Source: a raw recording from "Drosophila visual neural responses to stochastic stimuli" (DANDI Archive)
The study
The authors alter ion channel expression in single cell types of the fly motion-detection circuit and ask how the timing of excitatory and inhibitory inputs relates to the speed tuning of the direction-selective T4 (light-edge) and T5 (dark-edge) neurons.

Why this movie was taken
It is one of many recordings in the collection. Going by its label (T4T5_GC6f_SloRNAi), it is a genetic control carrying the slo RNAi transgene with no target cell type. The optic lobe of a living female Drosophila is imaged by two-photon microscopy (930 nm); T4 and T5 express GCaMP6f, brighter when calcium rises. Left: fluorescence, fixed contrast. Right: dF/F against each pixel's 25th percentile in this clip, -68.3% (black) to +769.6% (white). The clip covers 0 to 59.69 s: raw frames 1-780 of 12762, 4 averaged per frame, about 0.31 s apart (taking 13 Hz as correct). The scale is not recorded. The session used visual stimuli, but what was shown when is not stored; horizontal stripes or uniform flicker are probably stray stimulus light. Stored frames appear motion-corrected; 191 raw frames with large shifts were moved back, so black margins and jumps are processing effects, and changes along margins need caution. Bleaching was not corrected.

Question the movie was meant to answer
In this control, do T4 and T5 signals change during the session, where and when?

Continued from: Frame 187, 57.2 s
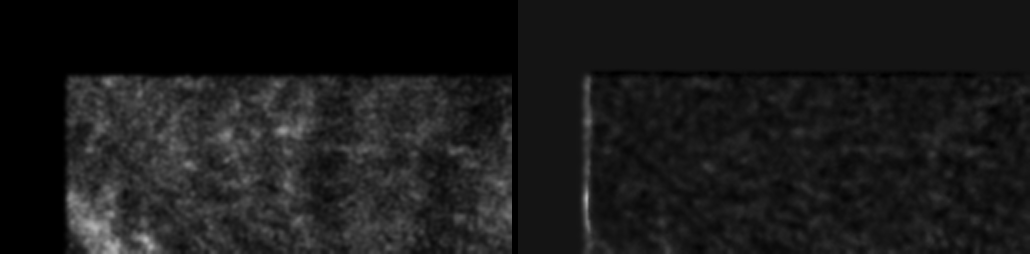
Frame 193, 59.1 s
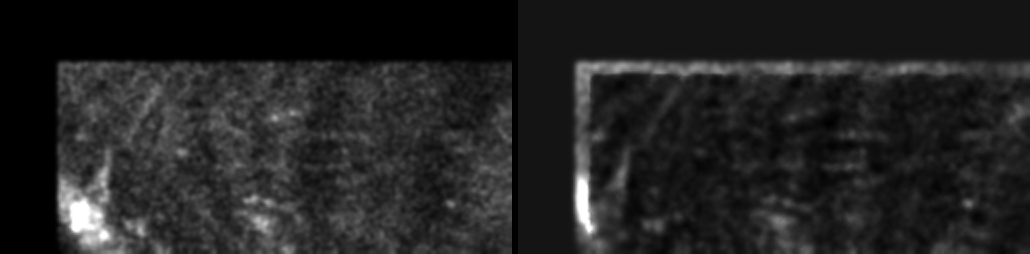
The corner tissue gives a calcium response as the T4/T5 neuropil stays near rest until 58.8 s. It brightens step by step from about 58.5 s and by 59.1 s is nearly twice as bright as at 57.2 s, keeping its broad lobed form, as it did before the first wave at 11 s. The brain shifts repeatedly from 57.5 s, so focus may add to the change, but a rise over several frames through different shifts is hard to explain by refocusing alone. The most intense dF/F there lies on the margin and cannot be trusted.

Several neurites also stand out at 59.1 s. A tapering process on the corner tissue, slanted fibres above it and a small spot beyond the dark band were at least partly visible at 58.5 s, so these are probably resting, indicator-rich neurites brought into focus.

A compact group of short streaks low in the neuropil beside the band is more likely early calcium entry. It was absent at 58.8 s, its dF/F reaches two to three hundred percent, and it lies where the first wave began, just after a similar rise in the corner tissue. A new upward wave may be starting; spread to neighbouring columns or decay in place would support that. The thin lines crossing the band could be stray light.

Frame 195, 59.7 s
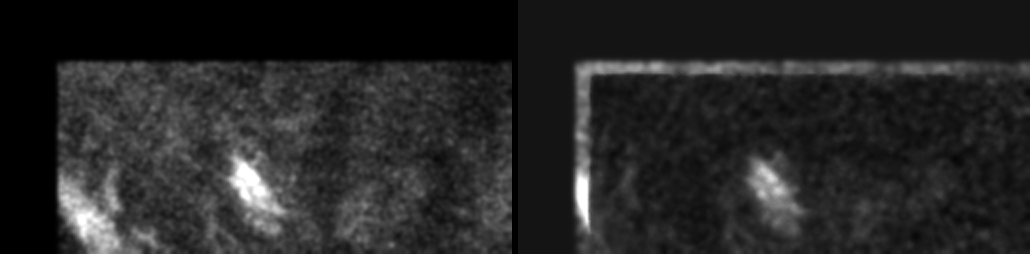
T4/T5 neurons beside the dark band give a strong new calcium response. The faint streaks of 59.1 s become an intense cluster at the same site by 59.4 s, with dF/F up by several hundred percent while the margins barely move. Those streaks were therefore the onset of calcium entry. The corner tissue is at its brightest by 59.4 s and slightly dimmer by 59.7 s, so it again leads the neuropil, as at 10.2-11.4 s.

By 59.7 s the active region extends up the neuropil as a slanted cluster, while its lower part dims. The process beside the corner tissue shifts slightly the opposite way, so sliding tissue does not explain the advance. Neighbouring columns are probably being recruited in the same order as in the first wave, perhaps by another edge, though blurring suggests a depth change that may alter the cluster's outline. The diffuse background is rising again, which, if it is stray screen light, points to a light edge as at the first wave. Across the band, only a weak glow appears, but it is confined to the lower neuropil, much as the partner was at the same early stage of the first wave, at 11.4-11.7 s.

The clip ends before decay. In this control, activity comes as brief, local or travelling responses separated by long quiet periods.

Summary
T4 and T5 compare light-edge and dark-edge inputs from neighbouring columns. Timing offsets between excitation and inhibition favour one direction of motion, and GCaMP6f reports the resulting calcium. Here most neurites stay near resting calcium, interrupted by brief responses about every 10-13 s. The first wave (11.1-12.9 s) travels up the neuropil, with a partner across the dark band trailing by about 0.3 s, perhaps dendrites and terminals of the same columns. A weaker response (23.7-25.2 s) lights a string of puncta and climbs the far side. Small puncta step upward at 32.3-33.2 s, perhaps through focus. Paired clusters then run downward at 34.2-35.4 s, and a weaker wave does so at 45.8-47.4 s. A small group at the upper edge probably responds at 36.6-37.5 s. The clip ends as a cluster ignites at 59.1-59.4 s and extends upward. The corner tissue brightens about a second before the first wave and about 0.5 s before the last. Recruitment of neighbouring columns by passing edges would explain the waves, and falling input with calcium clearance their decay. Brain movement also brings resting neurites in and out of focus.

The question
Yes: T4/T5 signals change, but this movie answers the question only partly. Clear responses occur beside the dark band, usually on both sides, at 11.1-12.9, 34.2-35.4, 45.8-47.4 and 59.1-59.7 s; the 23.7-25.2 s response is weaker and the edge response at 36.6-37.5 s less secure. The frames at 34.8 and 59.7 s show compact clusters with strong dF/F, against quiet neuropil at 0.0 and 42.8 s. The responses are probably driven by the stimulus: two other slo-RNAi controls respond at nearly the same times. T4 cannot be separated from T5 by position, layers cannot be assigned, and stimulus timing is not recorded, so direction tuning cannot be judged. The clip covers about 6% of the recording, and without a targeted knockdown it says nothing about Slo's effect.

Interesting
1. The diffuse background steps up around 9-12 and 33-37 s, down around 21.5-25.5 and 44-49 s, and starts up again near 58 s, in the dark band as well as the neuropil. It does so in other flies too, so it is probably stray screen light. If so, the waves at 11, 34 and 59 s followed light edges and those at 24 and 46 s dark edges, suggesting T4 and T5 respectively. Edges moving one way, then the other, would explain the upward and downward order. I am confident of the order and steps, less of the cause; stimulus logs would test it.

2. The corner tissue roughly doubles its brightness with the waves at 11 and 59 s but shows no comparable rise at 24 or 46 s. It may hold columns reached earlier by the same edge, or mainly T4 processes. Confidence is low; labelling T4 or T5 alone would decide.

3. Brain movement accompanies several responses (23-25 s, 33-34 s, 59.1 s). Behavioural state might raise T4/T5 gain, or a stimulus might provoke both; refocusing could also create the association, since movement often occurs without a response. This is a guess. A calcium-insensitive reference fluorophore, with walking recorded in darkness and during stimuli, would separate these.

